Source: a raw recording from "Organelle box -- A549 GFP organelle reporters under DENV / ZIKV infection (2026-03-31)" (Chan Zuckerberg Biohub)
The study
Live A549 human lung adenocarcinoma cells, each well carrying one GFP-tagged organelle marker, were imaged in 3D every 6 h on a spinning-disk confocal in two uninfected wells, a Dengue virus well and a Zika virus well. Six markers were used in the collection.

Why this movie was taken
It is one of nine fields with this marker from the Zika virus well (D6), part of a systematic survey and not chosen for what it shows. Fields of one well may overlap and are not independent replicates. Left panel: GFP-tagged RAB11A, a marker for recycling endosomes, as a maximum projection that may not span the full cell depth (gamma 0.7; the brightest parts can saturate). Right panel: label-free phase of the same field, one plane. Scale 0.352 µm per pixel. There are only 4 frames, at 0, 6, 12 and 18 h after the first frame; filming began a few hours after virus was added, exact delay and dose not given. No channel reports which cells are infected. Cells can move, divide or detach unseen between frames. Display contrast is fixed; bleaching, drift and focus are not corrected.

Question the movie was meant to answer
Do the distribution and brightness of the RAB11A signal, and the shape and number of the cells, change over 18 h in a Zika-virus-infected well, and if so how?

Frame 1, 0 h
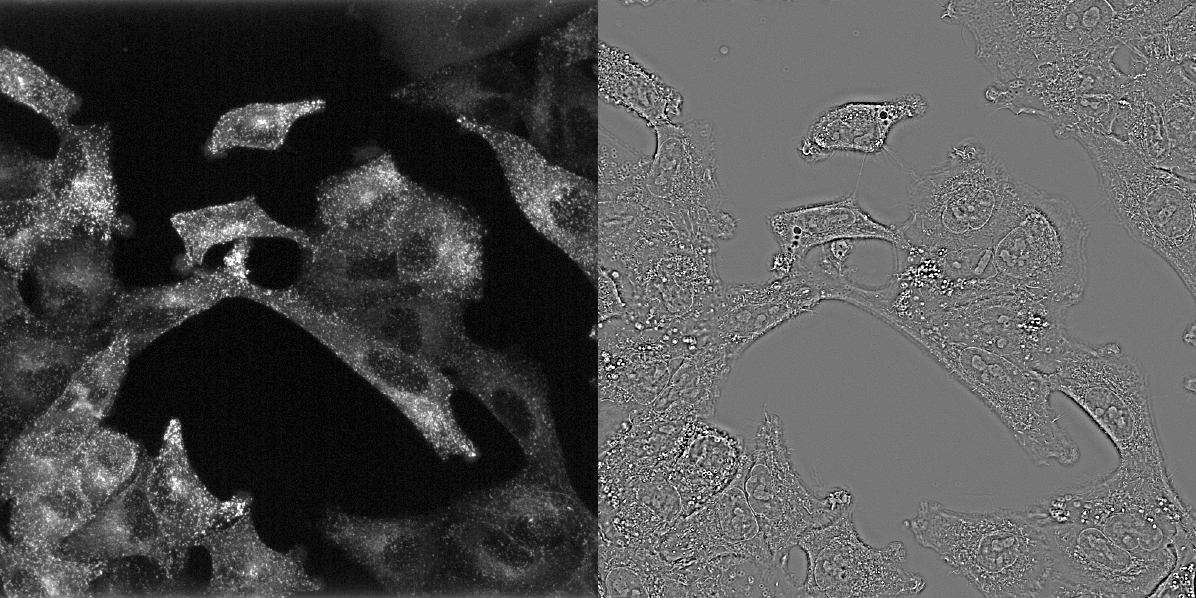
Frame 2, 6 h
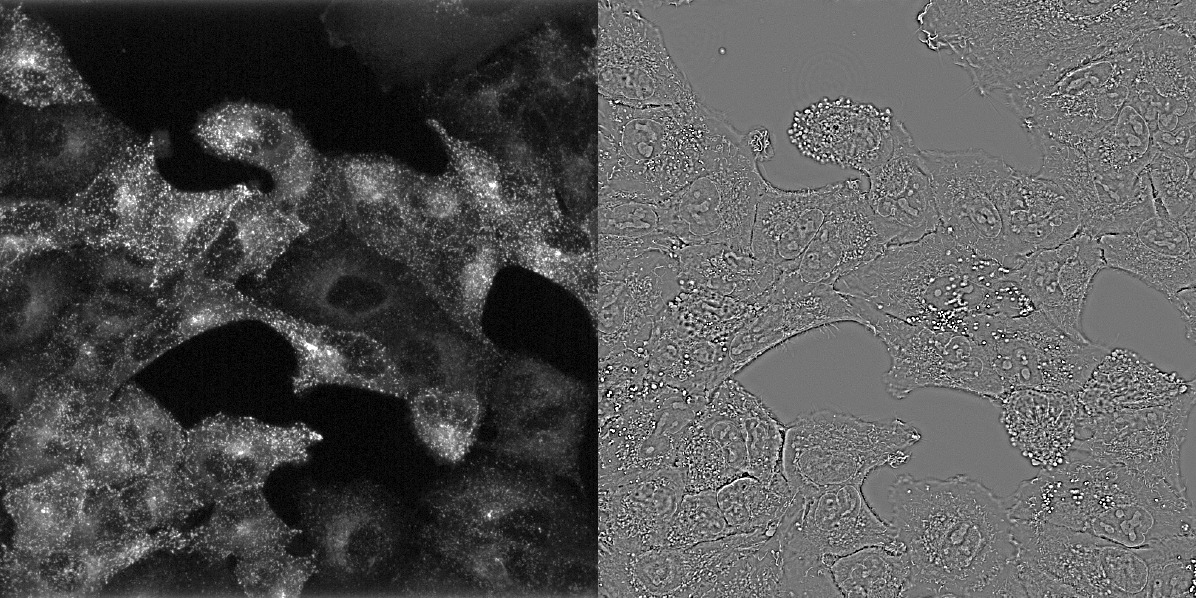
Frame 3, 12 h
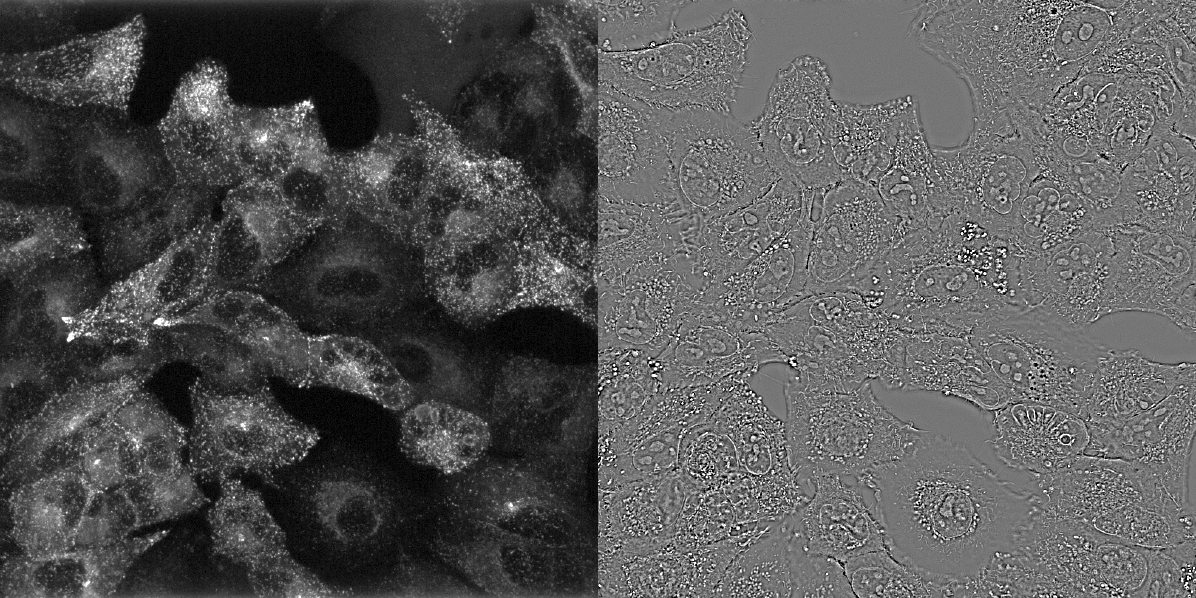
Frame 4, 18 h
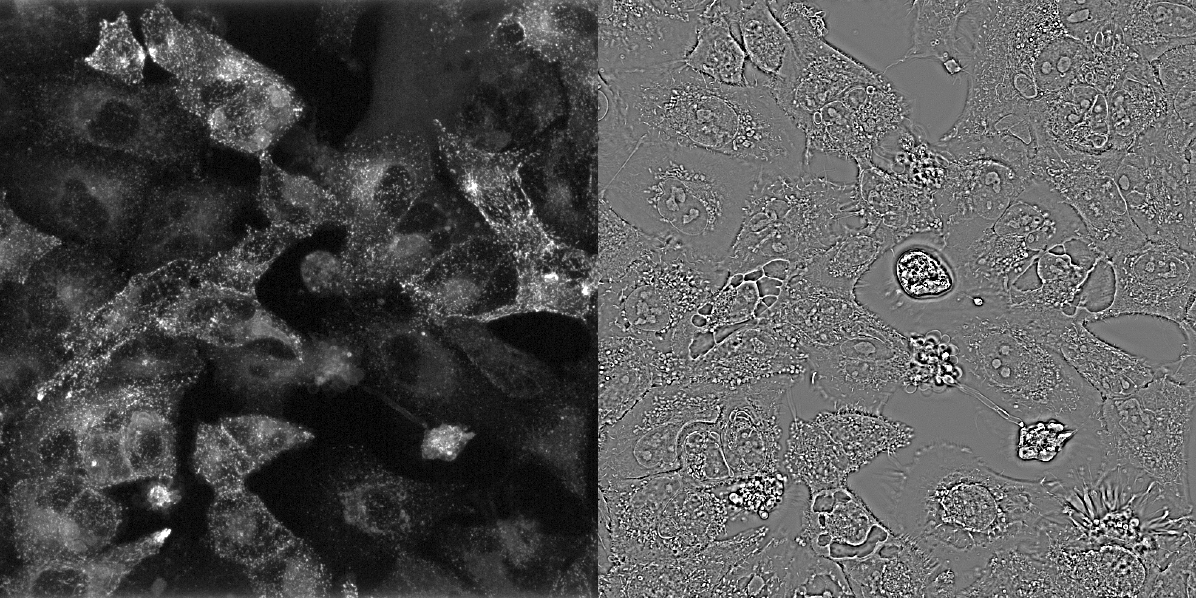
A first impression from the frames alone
Surface beads, then radial clear compartments, then collapse in one probable cell. Seen: a compact cell with a beaded rim at 6 h is replaced at 12 h by a cell at the same gap with radial ridges or elongated clear spaces, and RAB11A puncta around dark areas. At 18 h a shrunken, tethered body lies there. Inference: a staged sequence in which internal vacuolation comes before collapse, unlike two other beaded cells that seemed to flatten again. If real, the radial stage marks the point at which beading no longer reverses. Identity is inferred across 6 h gaps, and the ridges could be surface folds of a contracting cell.

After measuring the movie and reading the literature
Probable petal-lobed nucleus in one cell, not vacuoles
In one cell of a Zika-exposed well, the radial "clear compartments" at 12 h look more like petals of a deeply lobed nucleus than vacuoles, though no DNA label confirms it, and a shrunken body lies at the same place 6 h later.

First, what could not be tested: these movies have no DNA, lamin or infection label and no z-slices, and everything concerns one cell. GFP exclusion, the one indirect test of a nuclear compartment, came out largely against my reading.

The first reader saw a beaded cell, then radial clear compartments, then a shrunken tethered body, and inferred vacuolation as a point of no return. The pictures are real. At 6 h the free edge is beaded and, by eye, radial lines are already present, although a radial score does not support them at that time. At 12 h about five narrow bright-outlined compartments point at the RAB11A-rich centre. About three of the five, and a larger one beside them, hold bright bodies like nucleoli; their outlines resemble nuclear outlines elsewhere, and no other nucleus is obvious. The neighbour of similar GFP brightness also has a multilobed nucleus. I favour a deeply lobed or multipart nucleus, at about 60%.

Against this, only one of four narrow compartments is darker in GFP than a cytoplasm patch: 7.9, against 16.1, 20.5 and 23.3, with cytoplasm at 14.5. Most nuclei here look dark. Because GFP is a maximum projection and phase a single plane, cytoplasm above or below could supply this signal; so could a leaky lobe, a fold or a bleb. Smooth bright patches like the one in the first compartment are common in every movie.

At 0 h the site held one elongated cell with one oval nucleus, and at 6 h two bright cells. A faulty division would explain two lobed nuclei, but was not filmed. The 18 h body is linked by position and brightness alone, and whether lobing had any part in the collapse is untested.

The parts are not specific to infection. Milder lobed nuclei occur in 5 of 5 other movies, both uninfected ones included; a beaded edge and a knobbly shrunken body occur in 1 of 2 uninfected movies. The many-petal form appeared in 0 of 5, by unblinded eye, with 2-3 frames of each enlarged.

The record has no paper. The nearest paper opened describes multilobed nuclei round a central zone in Zika-infected neural progenitors, read as mitotic catastrophe, but found them weak or absent in other cell lines. What remains new is one unlabelled A549 cell with a more extreme shape: worth a look in the archive's slices and nucleus channel, not a finding about Zika.

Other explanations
1. Surface folds or organelle-free cytoplasmic pockets/blebs: about 22%. For: GFP-filled lobes with a brighter rim; similar smooth GFP in phase-clear pockets without nucleoli in ZIKV_5 at 18 h. Against: outlines lie inside the cell, nucleolus-like blobs in several.
2. Cytoplasmic vacuoles (first reader): about 13%. For: closed bright outlines, a true ring vacuole at x467 y439, vacuole-like meshes in other cells at 18 h. Against: blobs inside, GFP not excluded, no separate nucleus visible. A mixture of 1, 2 and lobing makes up the remainder.
3. Staged, irreversible death marked by the radial stage: not supported. One cell, no recovery counts; radial lines may already be there during beading (eye yes; score weak).
4. Different cells: 6-12 h about 10%, 12-18 h about 25%.
5. Beads as ordinary edge or post-mitotic blebbing: plausible; seen in an uninfected cell at 6 h.

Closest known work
Nearest: PMC9093132 (opened, passages). ZIKV-infected human neural progenitors have multilobular nuclei at the cell periphery around central cytoplasm; lobules are lamin-bounded; about 60-70% of infected versus under 10% of mock cells; read as mitotic catastrophe. Same: multilobed nucleus displaced round a central zone. Differs: fixed progenitors, infection stained. It states that the defects were induced in progenitors but not in other cells, and were rarer and milder in U-2 OS, Vero and HEK293, which counts against carrying its virus effect over to A549. Left as new: only the many-petal form round a RAB11A hub, in one unlabelled A549 cell.
PMC7354628 (opened, passages): ZIKV/DENV alter nucleoporins and envelope in Huh-7 and it cites kidney-shaped nuclei in ZIKV infection; no petal lobing or live sequence.
PMC10766649 (opened, passages): SUN2 and cytoskeleton in flavivirus replication; passages returned did not describe lobing.
PMC4350100 (abstract only): YB-1 loss gives lobulated nuclei after faulty mitotic exit, without virus.
PMC9555206 (abstract only): ZIKV vacuoles and paraptosis in progenitors, nearest to the vacuole reading.

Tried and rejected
Smooth-GFP-patch search, 24 frames: patches are common and the strongest lie outside the target; several inspected hits were overlying or phase-clear cytoplasm. Not a specific signature.
Radial-ridge score: target 0.42 at 12 h, 0.24 at 6 h; straight gap edges dominate the top hits, so it fails as a detector and frequency is untested.
Segmentation merged the target with its neighbour at 12 h and could not isolate it at 0 and 6 h; no area time course is claimed.
No formal or blinded count of lobed nuclei was made, so no comparison of infected with uninfected wells is claimed. My first draft said 2-4 frames per movie were enlarged; it was 2-3.

